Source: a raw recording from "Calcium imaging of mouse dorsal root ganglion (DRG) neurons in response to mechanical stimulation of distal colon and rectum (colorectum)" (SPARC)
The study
The authors record sensory neurons in mouse dorsal root ganglia (T12 to S1) still connected to the colorectum ex vivo, to characterize their responses to mechanical stimuli and to osmotic and inflammatory chemicals, and where the responding neurons lie.

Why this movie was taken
It is one of many recordings, not chosen for what it shows, and may be uneventful. It shows the S1 ganglion of mouse 20200917 (saline group). The file name indicates graded colorectal distension (steps from 15 to 60 mmHg); onset times are not recorded. VGLUT2 neurons express GCaMP6f (brighter when calcium rises); widefield. Only a small share of a ganglion's neurons serve the colon. Left: fluorescence as deposited, reduced in size. Right: the same field, aligned, showing each spot's rise over its baseline relative to its surroundings (black none, white 7%), lightly smoothed in space and time. The right panel hides changes shared by the whole field; focus shifts, movement or debris can light it up, and rings or crescents when tissue shifts are probably dust on the optics. There are 175 frames, one in 7 of 1225, so brief events can be missed. No time stamps; complete recordings of this series last about 30 to 35 s. Scale not recorded.

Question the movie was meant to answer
Do any neurons in this ganglion change their calcium signal during colorectal distension, and if so, which, when and how?

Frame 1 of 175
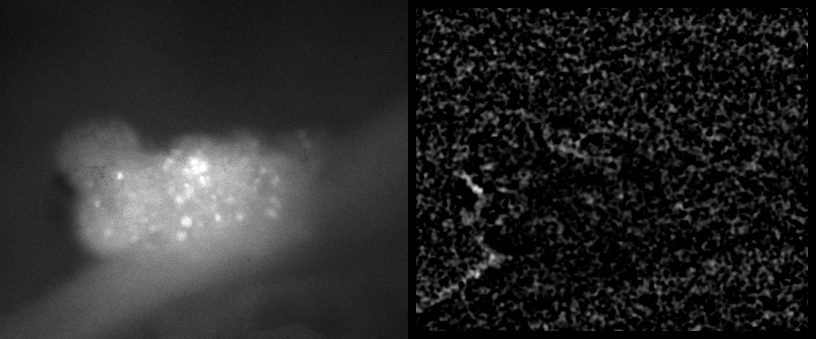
The S1 dorsal root ganglion holds the cell bodies of sensory neurons, each sending one axon branch to the periphery and another to the spinal cord. A few of these neurons innervate the colorectum, which sacral ganglia typically reach through the pelvic nerve. From other work, stretch of the gut wall opens mechanosensitive channels in their endings. The resulting spikes travel to the ganglion and invade the soma, where voltage-gated channels admit calcium and GCaMP6f brightens, then dims over a fraction of a second to seconds as calcium is cleared. Graded distension therefore asks which somata fire, at what pressure, and whether they adapt or keep firing.

For now the ganglion appears to be at its baseline. Several dozen VGLUT2 somata stand out from the hazy glow of out-of-focus tissue, with a dense bright group near the upper middle of the ganglion. Their brightness alone does not mean they are firing, since it also reflects indicator expression, resting calcium and depth. No soma-sized spot clearly rises above baseline; the strongest change follows the ganglion's margin and the adjacent tissue edge as a broken line, which fits a slight shift of the tissue better than neuronal calcium. Whether distension has begun cannot be told from this frame.

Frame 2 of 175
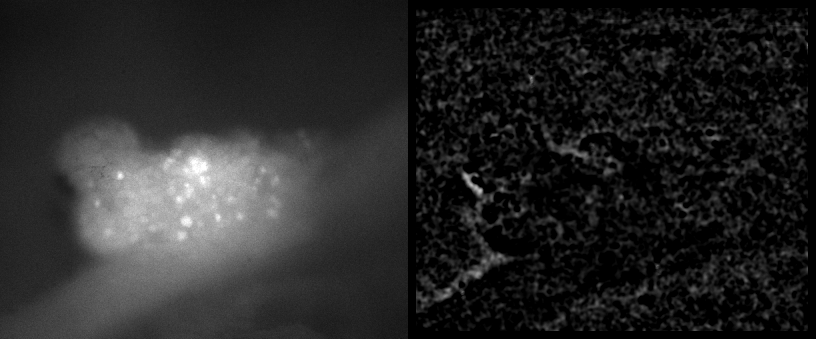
The ganglion's neurons remain at rest as far as this interval shows: no VGLUT2 soma gains a compact, cell-sized rise in GCaMP6f signal, and the bright group near the upper middle stays as it was. The interval is only about 0.2 s if this recording has the usual length, yet a burst of spikes in a colonic afferent could begin to lift somatic calcium within that time, so the quiet suggests that no visible neuron has just started firing strongly. Weak firing, or neurons deep in the haze, could still go unseen.

The signal along the ganglion's margin persists and is a little more continuous, now clearer on the upper edge too, with dark patches beside it. Paired gain and loss along a boundary supports the earlier reading of a slight tissue displacement. Distension could tug the ganglion through its attached nerve, but so could bath flow or drift, so this movement does not date the stimulus.

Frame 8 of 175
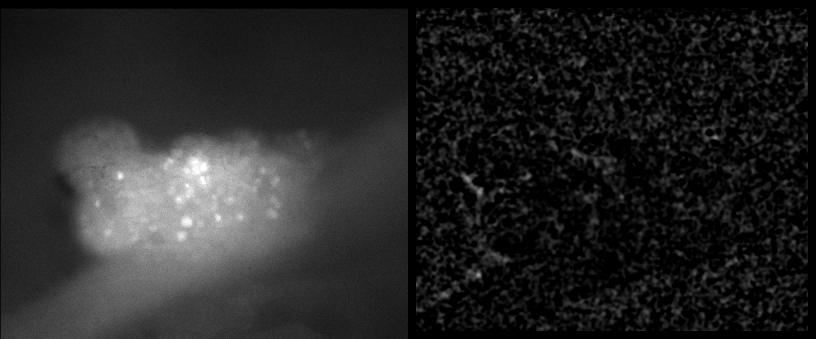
The ganglion is now pulled to a new position, probably because the first distension step has begun to tug on it through the attached nerve, while its VGLUT2 neurons stay quiet. The signal along the margin and adjoining tissue edge holds fairly steady, then weakens over the last two frames, just as a blank strip appears at the top of the field where the recording was realigned to follow a real shift. The bright outline therefore marked the ganglion's resting position before the stimulus, and its fading marks the departure from it.

The same shift begins at almost the same frame in another recording of this ganglion and in an S1 ganglion from another mouse, which points to a programmed stimulus and not to drift. In the published form of this preparation, computer-controlled valves step the pressure through 15, 30, 45 and 60 mmHg for 5 s each (PMC6513768). Pressure was not recorded here, so the dating is an inference. No soma, including those in the bright upper group, shows a rise across these frames, but the step is too young to exclude a response.

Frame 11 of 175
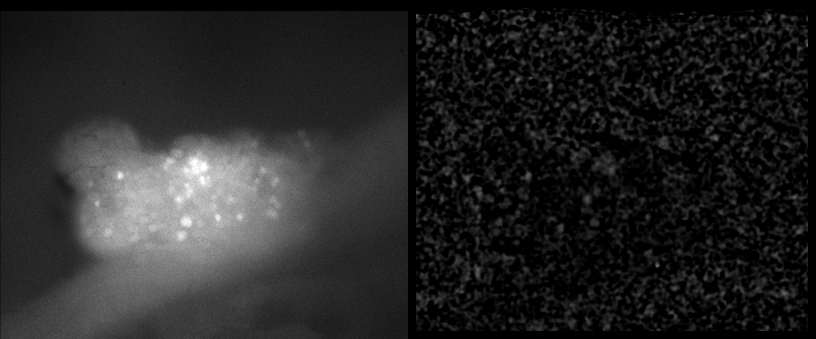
The ganglion completes its shift by about frame 9 and then holds still, as a preparation held at a constant pressure should. The signal along its margin fades within about two frames and is nearly lost in noise, because the tissue has left the resting position that the outline marked. If this is the first and lowest pressure step, low-threshold colorectal afferents would be the ones to answer it (PMC6513768).

With the margin dim, a faint, diffuse elevation is easier to see over the bright upper group, along with weak spots at a few other bright VGLUT2 somata. They were already present before the shift and hold level through it, without the clear rise of a somatic calcium transient. Several bright cells standing slightly high together probably reflects a small focus difference or mild bleaching relative to the baseline. Low, steady calcium elevation in a few neurons cannot be excluded, but none visibly responds as the step begins.

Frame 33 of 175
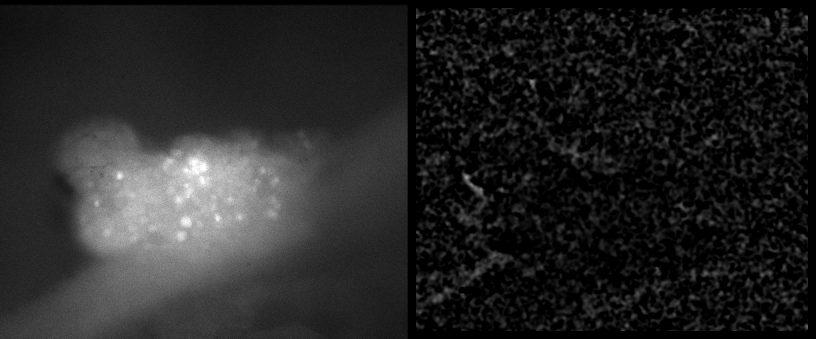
The ganglion stays held in its displaced position until frame 31, then moves back toward its resting position at frame 32, which probably marks the end of the first distension step. The hold lasted about 23 frames, a little over 4 s at the usual recording length and close to the published 5 s step (PMC6513768). Throughout it, no VGLUT2 soma shows a GCaMP6f rise above noise, so no low-threshold afferent among the clearly visible neurons fires strongly. Weak firing could be missed, because the widefield haze dilutes a single soma's change. The faint elevation over the bright upper group declines gradually into the noise, and such slow fading of neighbouring cells together fits bleaching or a focus difference better than separate calcium transients.

In the last few frames the outline returns along the ganglion's notched end, its upper margin and the adjoining tissue edge, while the blank strip at the top narrows by half. The tissue is swinging back to where it began, and no soma brightens with the release.

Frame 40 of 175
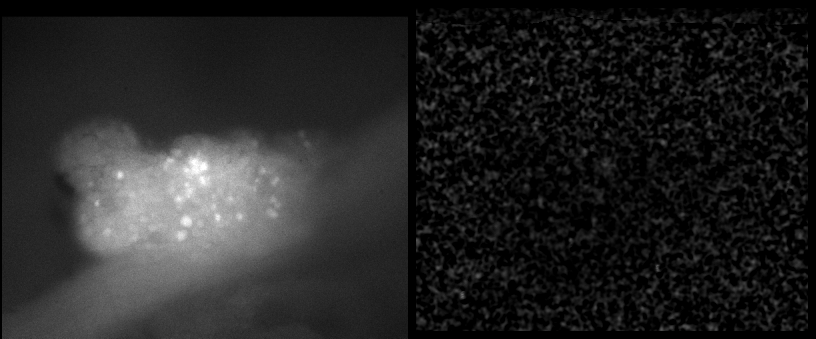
The ganglion rests close to its opening position between pressure steps, then is pulled away again at frame 40, probably by the second distension step. The outline along the notched end, upper margin and adjoining tissue edge is strongest around frames 36 to 38 and is lost by 40, exactly as the blank strip at the top widens within one frame. The rest lasted about 8 frames, or 1.5 s at the usual recording length, and the shift now is larger than the first. Stronger distension would stretch the gut wall and its nerve further, although the pull on the ganglion need not scale simply with pressure.

Two faint spots just inside the notched end, near bright VGLUT2 somata, stay level and vanish with the margin, so they are probably cell edges displaced by the same movement. No soma shows its own GCaMP6f rise during the rest or as the new step begins.

The same two onsets occur at matching frames in the other recordings mentioned earlier, which strengthens the case for a timed pressure stimulus over gut contractions or bath flow.

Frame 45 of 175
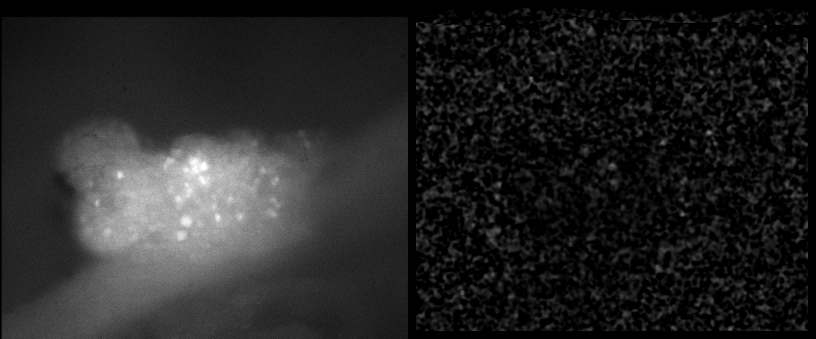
The ganglion is held steady at what is probably the second pressure step, and its neurons stay near baseline. Because it has been pulled further than during the first step, a new boundary now shows: a weak arc along the lower lobe's margin at the notched end, present since the shift and level through these frames. Pinpoint spots at the ganglion's far upper edge accompany it. They are probably small bright cells brought slightly into focus by the pull, since onset together at opposite ends fits a displacement or tilt better than calcium entering one soma. A dim or deep neuron beneath the arc cannot be ruled out.

The bright upper group shows only weak flecks that do not build. In roughly the first second of the step, when afferents often fire fastest before adapting, no prominent neuron shows a GCaMP6f transient.

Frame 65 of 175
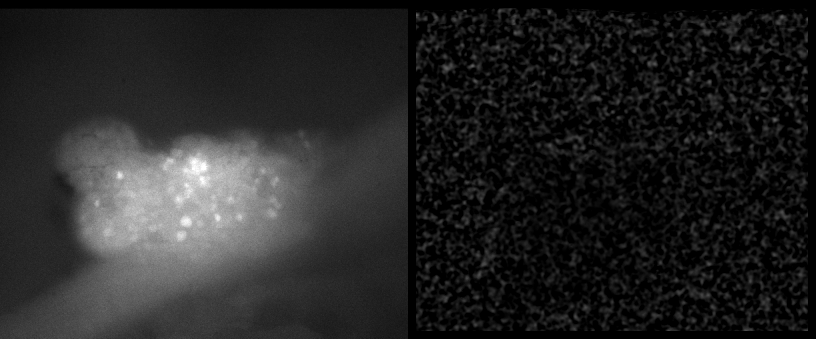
The ganglion is held at what is probably the second pressure step until frame 64, and its visible neurons remain near baseline throughout. The tissue barely moves for about 24 frames, or 4 to 5 s at the usual recording length. The weak arc at the lower lobe's margin holds nearly level and fades only near the end, so it reports a sustained displacement and not a calcium transient. No VGLUT2 soma shows a GCaMP6f rise that stands clear of noise, so strong firing is unlikely among the clearly visible neurons, although a few spikes could be lost in the haze.

At frame 65 the blank strip at the top narrows sharply as the ganglion swings back toward its resting position, probably because the step is released. The pinpoint spots vanish with it. Those on the ganglion's far edge are probably small cells going out of focus again, while the one outside the ganglion is probably dust on the optics.

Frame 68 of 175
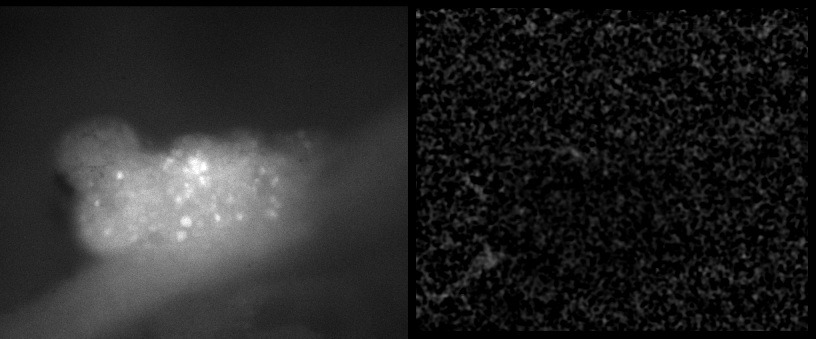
The ganglion settles back to its resting position after the second pressure step, and its neurons show no response to the release. Most of the return happened by frame 65; the blank strip at the top narrows only a little more here, a slow creep that a stretched gut wall and nerve would show as they relax. The outline returns first where the lower lobe meets the adjoining tissue edge and at the notch, then along the dip in the upper margin. These boundaries also lit up at rest in the opening frames and after the first step.

No VGLUT2 soma, including those in the bright upper group, gains a compact GCaMP6f rise. The brightest patch sits at the junction of lobe and tissue and not on a visible cell body. An afferent excited by unloading would be expected to brighten about now, so none of the clearly visible neurons appears to do so strongly.

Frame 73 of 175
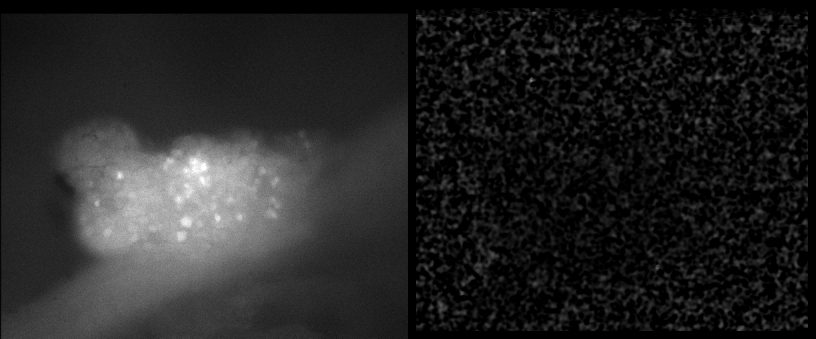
The ganglion is pulled from rest again at frame 73, probably by the third distension step, with no sign yet that its neurons fire. The outline at the notch and along the junction of lower lobe and adjoining tissue is clear through frame 71 and fades at 72 and 73, while the blank strip at the top widens within one frame. This shift is smaller than the second, so the pull on the ganglion does not rise steadily with step number. The same smaller third shift appears in the other recording of this ganglion, which suggests a property of how this gut and nerve lie in the bath and not a missed stimulus.

The onsets now fall near frames 8, 40 and 73, about 6 s apart at the usual recording length, with holds of about 24 frames separated by rests of about 8. Abrupt shifts in both directions with steady holds between them are what timed pressure steps would produce; rhythmic contraction or drift should not be so square. No VGLUT2 soma gains a GCaMP6f rise during the rest or as this step begins.

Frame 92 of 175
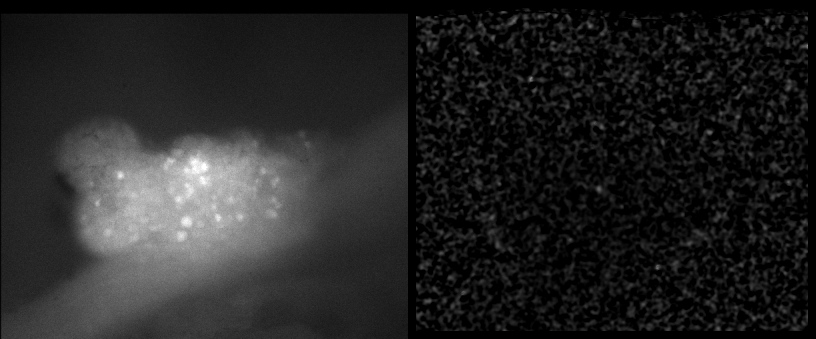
A small VGLUT2 soma just below the bright upper group takes up calcium late in what is probably the third pressure step, the first cell-sized rise of the recording that stands out from noise. Its spot builds from about frame 87 to 92, over roughly a second at the usual recording length, and is about the size of the small somata around it. A single afferent beginning to fire would look like this, since spikes load calcium only into their own soma.

The tissue has been held still since frame 73, as the steady blank strip shows, and neighbouring bright cells do not change with it, so displacement is an unlikely cause. The faint arc at the lower lobe does not follow the same course. The rise is small, about 2% above its surroundings, and it starts some 14 frames, or 2.5 to 3 s, after the step's onset. A slowly recruited distension-sensitive afferent could respond this late, but a spontaneously active cell that happens to fire here is just as possible. No other soma responds.

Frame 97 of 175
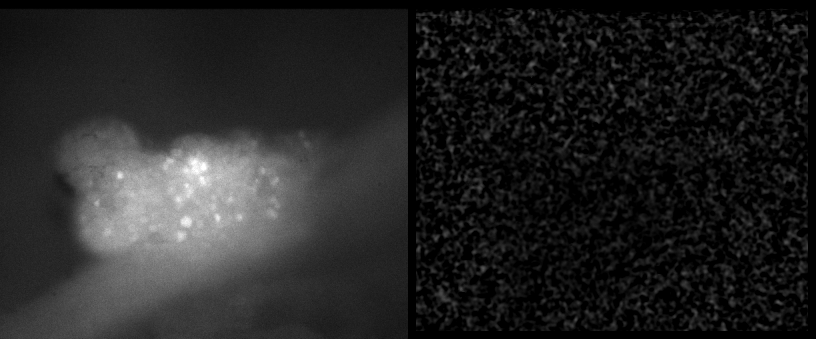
The small soma below the bright upper group clears its calcium: its spot is still near its peak at frame 93, dims at 94 and is back at baseline by about 96. The whole event lasted around 9 frames, or close to 2 s at the usual recording length, which suits a short, weak burst of spikes followed by calcium removal. It ended just before the tissue moved, and the lower lobe's arc kept its level meanwhile, so movement does not explain it. Whether distension evoked it remains unclear, because one brief event cannot separate a late mechanical response from spontaneous firing. No other VGLUT2 soma gains GCaMP6f signal.

At frame 97 the ganglion begins to swing back toward its resting position: the blank strip at the top narrows, and the pinpoint spot outside the ganglion, probably dust, vanishes. After a hold of about 24 frames this is probably the release of the third pressure step.

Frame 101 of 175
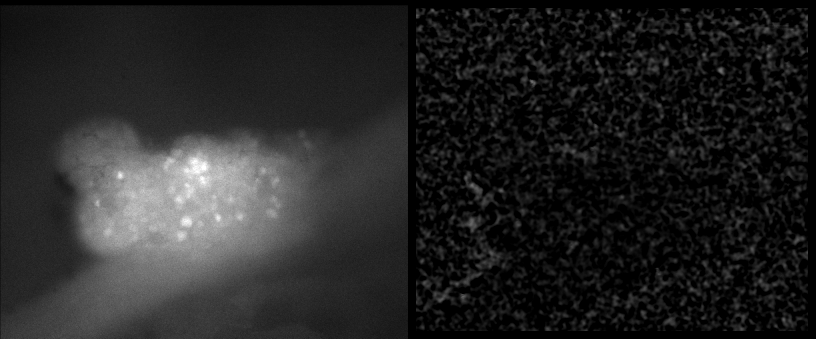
The ganglion is back near its resting position after the third pressure step, and its neurons are quiet. Most of the return is done by frame 98, and the tissue then holds with only slight creep. The outline comes back at the dip in the upper margin, at the lower lobe's junction with the adjoining tissue and at the notch, as in the earlier rests. The diffuse patch near the bright upper group lies along the margin and spreads thin by 101, unlike a somatic transient.

The small soma that brightened late in the third step stays at baseline, so its firing neither continued into the rest nor restarted with the release. No other soma responds. If the timing holds, the fourth and strongest step should pull on the ganglion near frame 105, when high-threshold afferents would have their best chance to fire.

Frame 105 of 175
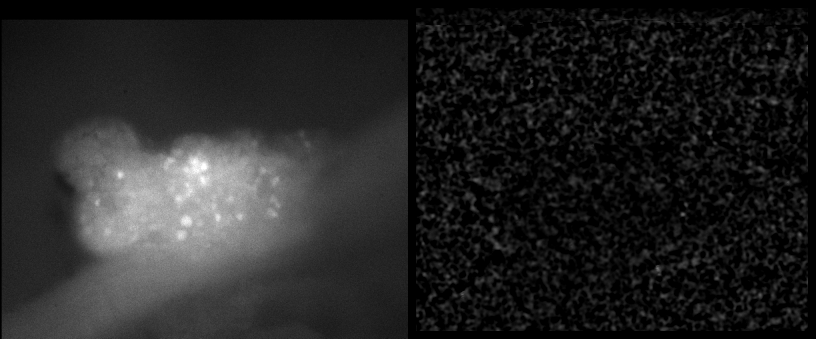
The ganglion begins to be pulled from rest at frame 105, as the timing of the earlier steps predicted, so this is probably the start of the fourth and strongest distension step. The outline at the notch and along the lower lobe's junction with the adjoining tissue holds through frame 103, then fades at 104 and 105 as the blank strip at the top widens abruptly. A faint streak appears at the lower lobe's margin, as it did when the second step carried the tissue furthest.

Onsets near frames 8, 40, 73 and 105 give four pressure steps at intervals of 32 to 33 frames, about 6 s at the usual recording length. That regularity, shared with the other recordings, fits valves better than gut contraction or bath flow. No VGLUT2 soma has yet brightened with this step, including the one that fired late in the third, but a somatic response may need several more frames to build.

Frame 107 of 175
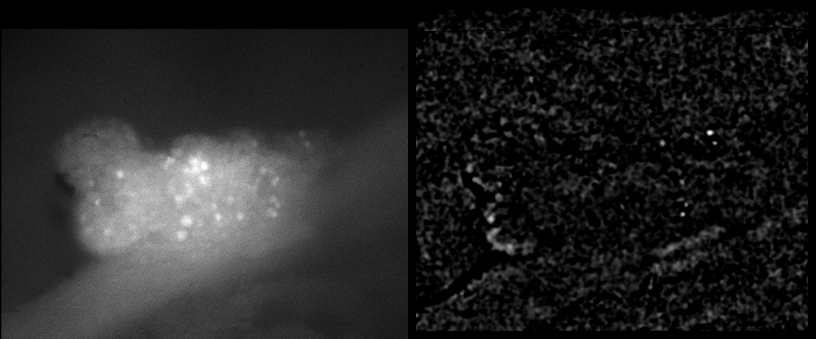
The ganglion is carried much further than in any earlier step, which fits the highest pressure of the staircase pulling hardest on the attached nerve. The blank strip at the top widens sharply again by frame 106, then barely changes at 107; the shift from rest is about twice as large as in the second step. The lower lobe's arc, the notch margin and two streaks along the adjoining tissue light up together, with a dark band beside the lobe. Paired gain and loss along boundaries fits a large displacement.

Several pinpoint spots also appear at once, on or beside small bright VGLUT2 somata at the end opposite the notch. They are probably small cells brought into focus as the ganglion is lifted or tilted. Simultaneous stepwise onset with the shift argues against separate calcium transients, although an onset burst in one of them cannot be excluded yet. A spot that decays during the hold, or outlasts it, would favour firing. The soma that fired late in the third step has not brightened.

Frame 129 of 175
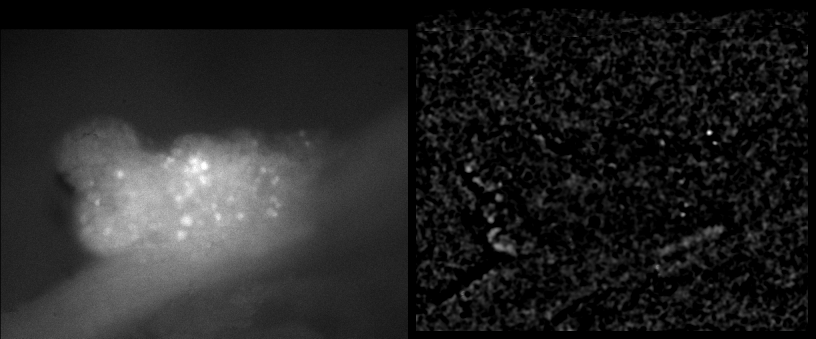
The ganglion is held at its furthest position for about 24 frames, or 4 to 5 s at the usual recording length, probably throughout the highest pressure step, and no neuron shows a clear calcium response. The blank strip at the top keeps its width, and the notch margin, lower lobe arc and streak along the adjoining tissue remain lit.

The pinpoint spots at the far end, and a few rounder ones beside small VGLUT2 somata near the notch, also stay nearly level. Slowly adapting afferents could hold calcium on such a plateau, but these spots grow with the size of the pull, while several bright somata elsewhere lose contrast at the same time. That exchange is what a tilt or focus change would produce.

No visible soma shows an onset burst that decays during the hold, and the cell that fired late in the third step stays at baseline until the last frame or two. High-threshold colorectal afferents, if any are visible here, therefore do not fire strongly even at this step; weaker firing could be lost in the haze.

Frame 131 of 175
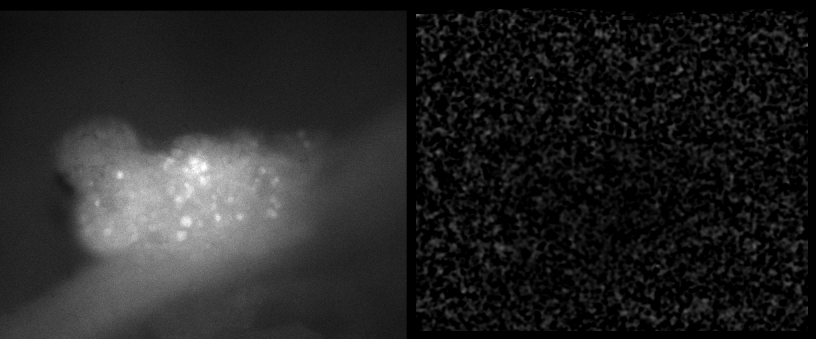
The ganglion swings back from its furthest position, probably because the fourth pressure step is released, and everything that looked like a plateau of activity disappears with it. Within two frames, about 0.4 s at the usual recording length, the lower lobe's arc, the streaks along the adjoining tissue, and the spots beside small VGLUT2 somata at both ends all weaken and are then lost in noise. The blank strip at the top narrows in step.

This answers the test set near frame 107: no spot outlasts the displacement or decays at its own pace, so displaced or refocused cells explain them much better than sustained firing.

Releases now fall near frames 32, 65, 97 and 130, each about 24 frames after an onset, completing the four steps expected of this stimulus. The small soma below the bright upper group may be edging above its baseline, but too weakly so far to tell from noise.

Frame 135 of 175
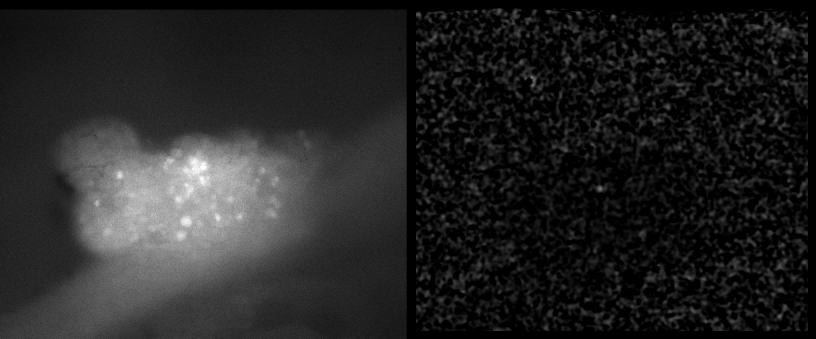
The small VGLUT2 soma just below the bright upper group, which fired briefly late in the third step, is taking up calcium again just after the fourth step's release. Its compact spot is scarcely visible through frame 133, faint at 134 and clearer at 135, and its fluorescence had been edging up since about the moment of release. Spikes entering a single soma would load calcium with this kind of build-up, and this time the lower lobe's arc and the notch margin stay dark.

The tissue is creeping only slightly toward its resting position, and nearby bright somata keep their contrast, so displacement or refocusing is a weaker explanation than firing. The rise sits on the same cell as before even though the tissue is held at a different position, which also argues against dust.

The timing is curious for a colonic afferent, because the gut should now be unloaded. A discharge that outlasts distension, a response to the release, or spontaneous firing would each fit.

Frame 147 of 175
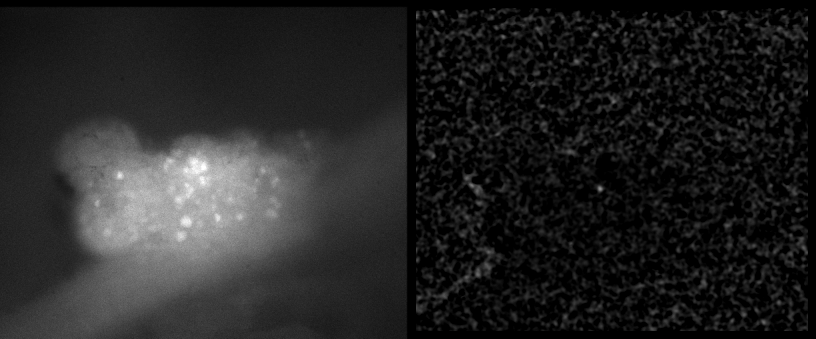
The small VGLUT2 soma below the bright upper group keeps firing after the last pressure step, to judge by the most persistent cell-sized calcium rise of this recording. Its spot dips around frame 137, recovers by 139 and strengthens to about 145, so it has lasted more than 2 s at the usual recording length. It now stands roughly 4% above its baseline relative to its surroundings. A GCaMP6f signal that holds this long needs repeated spikes, since calcium from one spike should clear within a second or so.

Movement is an unlikely cause. The tissue creeps slightly until about frame 141 and is then still, and the bright somata nearby keep their contrast while this one rises. The notch margin and the lower lobe's junction light weakly, as they do whenever the ganglion is near rest. The dark patch over the upper group is part of a slow decline that began well before this spot.

No fifth pull has come near frame 138, as expected if the staircase has only four steps. The firing is therefore outside the inferred distension, which weakens the case that pressure drives it.

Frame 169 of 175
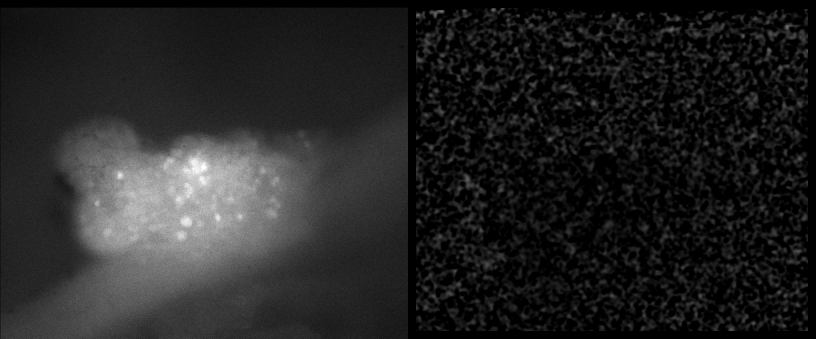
The small VGLUT2 soma below the bright upper group fires in two overlapping bouts and then falls nearly silent, with no matching movement of the tissue. Its spot fades through frame 151 and is weak at 154, though probably still above baseline, then returns by 158 and peaks at 162. It dims after 165 and is nearly gone by 169. Spikes that slow, resume and stop would load and clear calcium in this way, and the final fall over about a second suits GCaMP6f after firing ends.

The ganglion stays at rest throughout, with no shift larger than the small jitter of the realigned frames, and the somata around it keep a steady contrast through both bouts, the dip and the final decline. The notch margin and lower lobe's junction stay weakly lit on their own course. Refocusing of one bright cell is therefore unlikely.

The whole episode, from about frame 134, lasts some 6 to 7 s at the usual recording length and follows the inferred end of distension. A long after-discharge or spontaneous firing would fit. No other soma responds.

